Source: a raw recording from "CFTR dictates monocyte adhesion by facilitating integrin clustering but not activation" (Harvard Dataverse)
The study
The authors ask how CFTR, the channel mutated in cystic fibrosis, affects monocyte adhesion through integrins. Monocytes are perfused through a flow chamber, described in the paper as coated with P-selectin and ICAM-1.

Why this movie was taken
It is one of many fields recorded on three days, with or without the chemokine CCL2 and with 0, 10 or 50 µM inhibitor, to compare conditions; it was not picked for what it shows. Inhibitor compound and timing, cell source for this assay, shear stress and time since perfusion began are not recorded. The absence of CCL2 is inferred from the folder label. Greyscale is transmitted light with DIC-like relief; nothing is fluorescent, so integrins cannot be seen. Dark bands at top or bottom appear to be channel walls. Flow runs right to left (inferred). Single panel, 30 raw frames, 0.1 s apart (inferred), 0 to 2.9 s, about 0.97 µm per pixel (inferred), fixed contrast, no registration. Cell density differs between fields.

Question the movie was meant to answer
How do monocytes behave on the coated surface under flow with this inhibitor dose and no CCL2?

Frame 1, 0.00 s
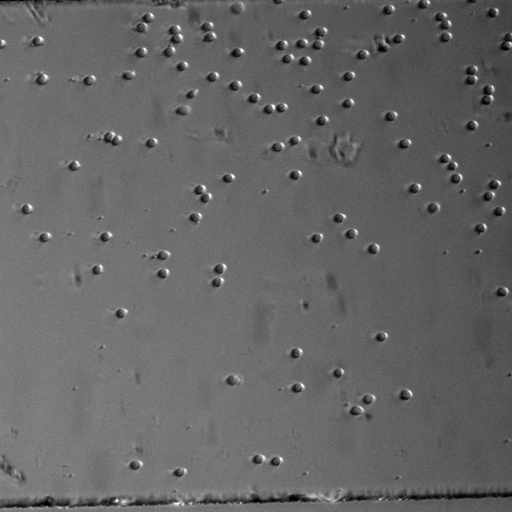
The blood monocyte system here is the capture step that precedes exit from a vessel, rebuilt on a coated chamber floor. From other work, P-selectin binds PSGL-1 on monocyte microvilli through fast, short-lived bonds, so cells tether and roll. ICAM-1 binds the β2 integrins LFA-1 and Mac-1, which hold a cell firmly only once inside-out signalling extends and activates them. Chemokines such as CCL2, acting through CCR2, normally supply much of that signal, though in neutrophils P-selectin binding to PSGL-1 can itself extend nearby β2 integrin within a second (PMC9692129). Here CCL2 is inferred to be absent and a CFTR inhibitor is present at 10 µM, so the test is how well selectin and weakly activated integrin hold monocytes against flow.

At this moment, nearly a hundred monocytes lie at or near the floor, most sharing one focal plane. Nearly all are compact and round, with no obvious spreading or polarised front, so none shows the shape change of a crawling cell. Many sit in pairs or short strings, and well over half crowd the third of the channel next to one side wall; captured cells may be catching others through L-selectin and PSGL-1, though slower flow beside the wall, uneven delivery or chance could do the same. A few blurrier cells are out of the focal plane or moving. One frame cannot separate rolling from arrest; displacement over the next seconds will.

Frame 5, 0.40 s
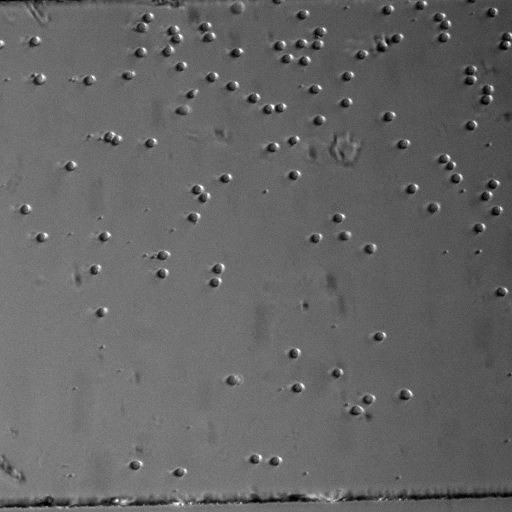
Most monocytes are rolling, not arrested. Cells across the floor have crept downstream, along the inferred flow, by about 0.7 to 3 µm in 0.4 s (median 1.3 µm, or 3 µm/s), with their round outline kept. This fits P-selectin–PSGL-1 bonds breaking at the rear of the cell while new ones form at the front. A minority, including seven of the twelve cells toward the lower wall, moved by no measurable amount; firm integrin adhesion or a long selectin pause would look the same this early.

One cell shows how fragile the hold can be: it slips about 16 µm in the first 0.2 s, smeared by its speed or lifted slightly from the floor, then sharpens and slows to under 2 µm per 0.1 s. Its load-bearing bonds probably failed together, and fresh tethers caught it again. Another cell in mid-field moved about 7 µm with growing steps, and looks softer now, perhaps starting a similar slip.

The few blurrier cells also stayed put, so their softness is not motion: they are held, but out of the focal plane or altered in shape.

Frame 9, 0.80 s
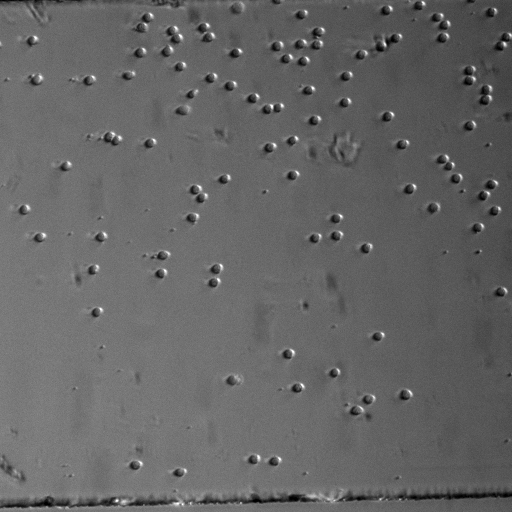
Monocyte rolling proceeds in unequal steps, as expected when a few selectin bonds carry each cell. Most cells advance only about 0.5 to 3.5 µm in 0.4 s, while three cover 6 to 8 µm. The softened mid-field cell did slip: it moved about 5.5 µm within 0.1 s, by 0.5 s, then sharpened and fell back to a slow roll of about 0.4 µm per 0.1 s by 0.7 s. A second cell, upstream of the string of rolling cells, blurred and jumped about 3.4 µm by 0.6 s, then also slowed. In neutrophils on P-selectin, the breaking of one load-bearing membrane tether gives just such a forward microjump (PMC4928115). Losing a tether probably frees the cell until fresh PSGL-1 bonds share the load again; brief integrin–ICAM-1 contacts could help brake it.

A minority, including most of the cells toward the lower wall, still hold position, which strengthens but does not prove firm adhesion. None has spread.

Some close neighbours now move by different amounts, one passing about 4 µm beside a nearly still partner, so those pairs are not rigidly joined, although capture by contact remains possible.

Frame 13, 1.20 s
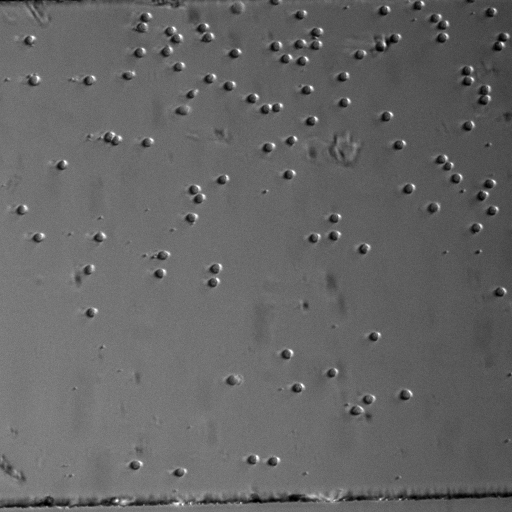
Slow rolling continues as the main behaviour: most monocytes advance 0.5 to 3 µm in 0.4 s and only one exceeds 5 µm. At a median near 3 µm/s, each cell must be carried by several overlapping bonds. In neutrophils, selectin-activated β2 integrin slows rolling by binding ICAM-1 (PMC9692129); the same may happen here without CCL2, but selectin bonds alone could suffice.

The contrast with free flow is now clear. Two faint streaks, probably monocytes, pass uncaptured, one near the lower wall at about 1.8 mm/s and one through mid-channel faster still, so bonds slow the rollers several hundredfold.

The fastest roller, on the downstream side, creeps about 1 µm in 0.2 s, then blurs and covers about 4 µm in the next 0.2 s, as if a load-bearing tether gave way. Near the upper wall, a cell that had moved less than 0.5 µm since the start begins to roll at about 0.9 s, so a hold of 0.8 s can be reversible.

Near the lower wall, two cells hold while a neighbouring pair creeps about 1 µm, so being near the wall is not what fixes a cell. Several fixed cells have still specks just downstream; these could be shed membrane or tether remnants, or simply debris. The fixed cells, most of them round and a few oval or tapered, keep their shape, consistent with adhesion without spreading.

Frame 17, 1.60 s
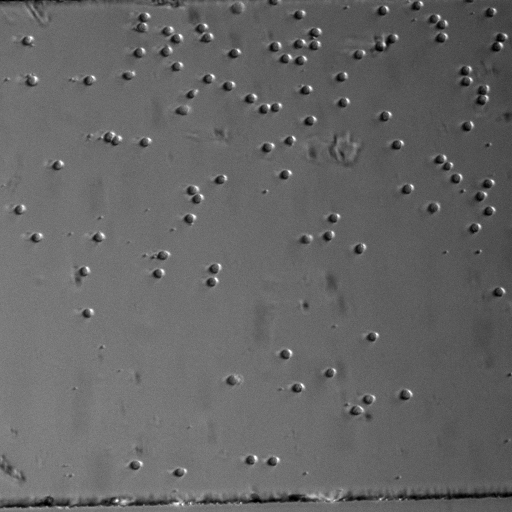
Rolling monocytes still depend on a small, changing set of bonds: most creep about 0.6 to 3 µm, but one of three mid-field neighbours lets go. It holds almost still until 1.4 s, moving only 0.4 µm in 0.2 s, then blurs and travels about 7.5 µm in the next 0.2 s, and it remains soft, so recapture is not yet shown. The sudden release fits failure of its last load-bearing tether. The cell just upstream crept closer first, to about 17 µm between centres, but never touched it, so collision did not trigger the slip.

The downstream cell that was slipping has slowed again to about 1 µm per 0.1 s, probably because fresh PSGL-1 bonds now share its load. Two more faint streaks cross the field at 1.3 to 1.4 s, probably free monocytes that pass without being caught.

The stationary minority persists, including cells well away from the walls and amid rollers, and a few oval or tapered ones among them hold that shape. Under the same inhibitor, these cells may differ in integrin activation or local ligand contact; a long selectin pause remains possible.

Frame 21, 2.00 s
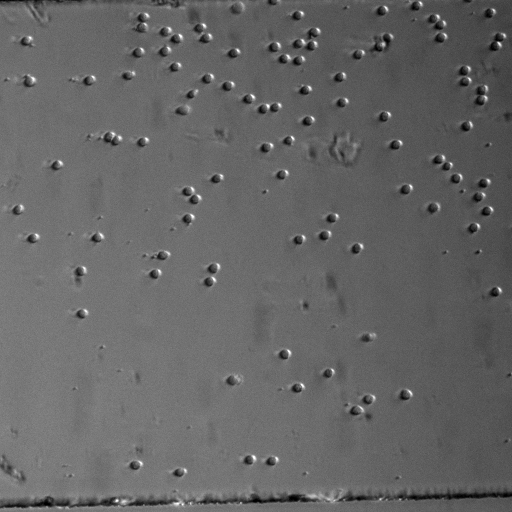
Recapture is now clear for the mid-field monocyte that had let go: it travels about 5 µm more by 1.7 s, sharpens, then creeps only about 2 µm over the next 0.3 s. So abrupt a brake suggests new PSGL-1 tethers took the load, perhaps helped by brief β2 integrin–ICAM-1 contacts.

As that cell settles, another slips. A monocyte in the sparser zone toward the lower wall rolls about 1.4 µm from 1.6 to 1.9 s, near the usual pace, then blurs and advances about 3.5 µm in 0.1 s. Ordinary rolling can therefore give way within a single frame, with no visible slowing or collision beforehand.

Most cells still creep about 0.7 to 3 µm in 0.4 s, and only two exceed 5 µm. Near the upper wall, a faster roller closes on a slower one, from about 14 to 12 µm between centres; the slower cell moves less than 1 µm, so neighbours under nearly the same flow can roll at very different speeds, probably because they hold different numbers of bonds. The fixed cells, round or tapered, keep position and shape without spreading, while faint streaks at 1.7 to 2.0 s suggest further free cells passing uncaptured.

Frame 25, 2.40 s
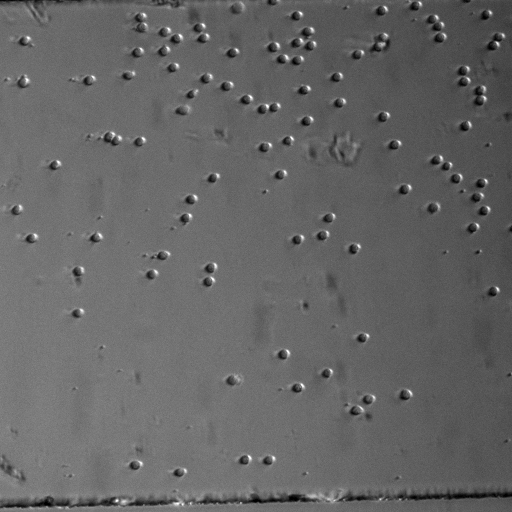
Complete loss of adhesion appears for the first time among the attached cells. One of two touching monocytes downstream of mid-field creeps well under 1 µm per 0.1 s, then lets go around 2.2 s, leaving a faint image where it sat and a streak running about 80 µm downstream. At 2.3 s only the continuing streak remains, running out of view at 1.1 mm/s or more, roughly three hundred times the usual rolling speed. The ghost and streak show release during a single exposure, then transport by the fluid. Its last P-selectin–PSGL-1 tethers probably failed together, and neither new tethers nor β2 integrin held it again in view. Its partner rolls on, about 4 µm in 0.4 s, so the contact did not bind the two firmly; it moves fastest just after the release, perhaps because it lost shelter or a brief tug.

The opposite outcome follows the slip toward the lower wall: that cell sharpens by 2.1 s and slows after 2.2 s, so it was recaptured.

Elsewhere slow rolling continues, and the fixed minority, including two cells near the lower wall, still holds without spreading. Release, recapture and stable holding therefore coexist under the same inhibitor dose.

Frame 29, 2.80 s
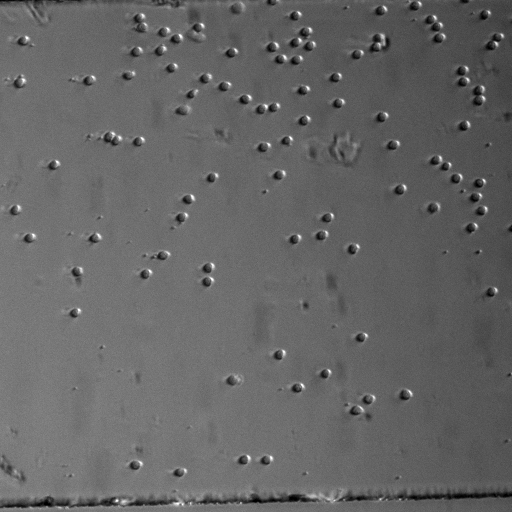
P-selectin-type rolling still carries most monocytes, and one more loses its hold as the recording nears its end. In the crowded zone near the upper wall, the lower of two close neighbours creeps only about 2 µm until 2.7 s, then fades to a blurred arc that bends downstream around its neighbour. Its neighbour moves 1 µm at most. The load-bearing tethers to the floor probably failed together, but a curved path rather than a straight one suggests that cell–cell contact still restrains it; whether it is recaptured or lost is unresolved. A free-flowing cell streaks close to the pair at this time, so a nudge from the fluid cannot be excluded.

Another roller, downstream, shows a complete step-and-pause: about 3.3 µm in the first 0.1 s, 2 µm in the next, then almost nothing. Most others creep 0.8 to 3 µm, while the fixed minority keeps both position and shape.

Without CCL2 and at this dose, capture and rolling therefore persist, alongside longer holds that could be β2 integrin–ICAM-1 adhesion. Under three seconds cannot prove arrest, and without the uninhibited fields nothing here can be credited to CFTR block.

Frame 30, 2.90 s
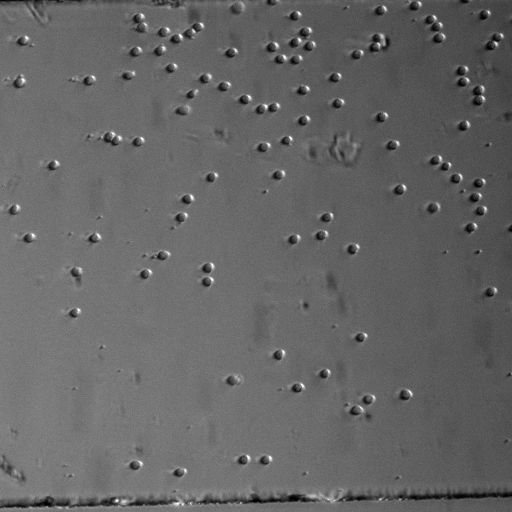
The monocyte that had just let go near the upper wall regains a hold by swinging around its neighbour. Its blur is gone, and a compact, sharply outlined cell now sits about 12 µm downstream and 5 µm across the flow from where it was at 2.7 s. The distance between the two centres is almost unchanged, about 11 µm or one cell width, while the cell has turned by roughly 60 degrees from beside its neighbour to its downstream side. Such a pivot fits a cell–cell bond, perhaps L-selectin with PSGL-1, with the slowly rolling neighbour serving as anchor; new PSGL-1 bonds to P-selectin on the floor, or flow around the neighbour, could also have guided it. With no later frame, its next speed is unknown.

Other rollers creep at most about 1 µm in this last 0.1 s, and the fixed minority stays put without spreading. Over 2.9 s, most slips in this field were followed by renewed slowing, with one clear loss, so tethering here is fragile but readily restored. How much β2 integrin or CFTR contributes still needs the comparison fields.

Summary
The chamber rebuilds the first steps of monocyte exit from blood. From other work, P-selectin–PSGL-1 bonds let cells roll, and activated β2 integrins binding ICAM-1 can hold them. Of roughly 95 monocytes, about four in five rolled throughout, at a median of 3.6 µm/s (most 2.4 to 7), while about one in five moved less than 0.5 µm from 0 to 2.9 s. The slowest roller still covered 5 µm, so the two groups are cleanly separated.

Rolling was uneven, as expected when a few bonds carry each cell. One cell slipped about 16 µm by 0.2 s. A mid-field cell slipped at about 0.5 s, and another let go after 1.4 s and had slowed by 1.8 s. A cell toward the lower wall slipped at about 2.0 s and slowed after 2.2 s. One cell left its touching partner at 2.2 s and was swept out at 1.1 mm/s or more. A last slip, at 2.8 s, became a swing around a neighbour and looked held at 2.9 s, without a later frame to confirm it. Failed tethers probably caused the slips, and new selectin bonds, perhaps helped by integrin or by a neighbouring cell, probably slowed the cells. At least seven faint streaks, probably free monocytes, passed uncaptured, and no new capture was seen. No cell visibly spread or crawled.

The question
The movie answers this partly. With 10 µM inhibitor and no inferred CCL2, most monocytes roll slowly, a minority hold still, and a few slip. Comparing 0.00 with 2.90 s separates rollers from stationary cells, 1.5–1.8 s shows release and recapture, and 2.2–2.3 s shows a loss.

The stationary cells fit integrin-mediated arrest, but 2.9 s is too short to exclude long selectin pauses; one cell held for 0.8 s before rolling. Neither integrin nor selectin is visible, and no cell is seen passing from rolling to lasting arrest.

Same-day fields give context, not proof. About a fifth to a quarter of cells were stationary in a sparser second 10 µM field, against roughly half without inhibitor (two recordings that largely overlap the same area), roughly half in one 50 µM field, and about nine in ten with CCL2 and no inhibitor. Rollers were slower without inhibitor, about 2 µm/s. The 10 µM fields thus hold fewer cells, but the 50 µM field does not continue the trend. Testing the inhibitor needs more replicates, with and without CCL2, matched for shear and time since perfusion.

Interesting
1. Stationary cells sit among rollers, and near the upper wall a roller passes within touching distance of one without dislodging it. Their spatial mixing is clear; the cause is not. Cells may differ in basal integrin activation, or the coating may be patchy. Longer recordings with β2-blocking antibody, antibodies to activated integrin and ICAM-1 mapping would separate these.

2. Several stationary cells have still specks just downstream. They could be membrane remnants or sling-like tethers, described in neutrophils at high shear (PMC4928115), but similar specks lie scattered away from cells in the uninhibited recordings, so debris or left-behind fragments are at least as likely. A membrane dye with TIRF imaging would test it.

3. Most clear slips end in renewed slowing within a few tenths of a second, so reserve PSGL-1 may make rolling self-correcting. In the last one the cell kept about 11 µm from its neighbour's centre while swinging roughly 60 degrees around it, as if held by a cell–cell bond, whereas the cell lost at 2.2 s also had a touching partner. The pattern is fairly certain, though from few events; the mechanism is a guess. Faster imaging across graded P-selectin densities, with β2 or L-selectin blocked, could show what brakes the cells.

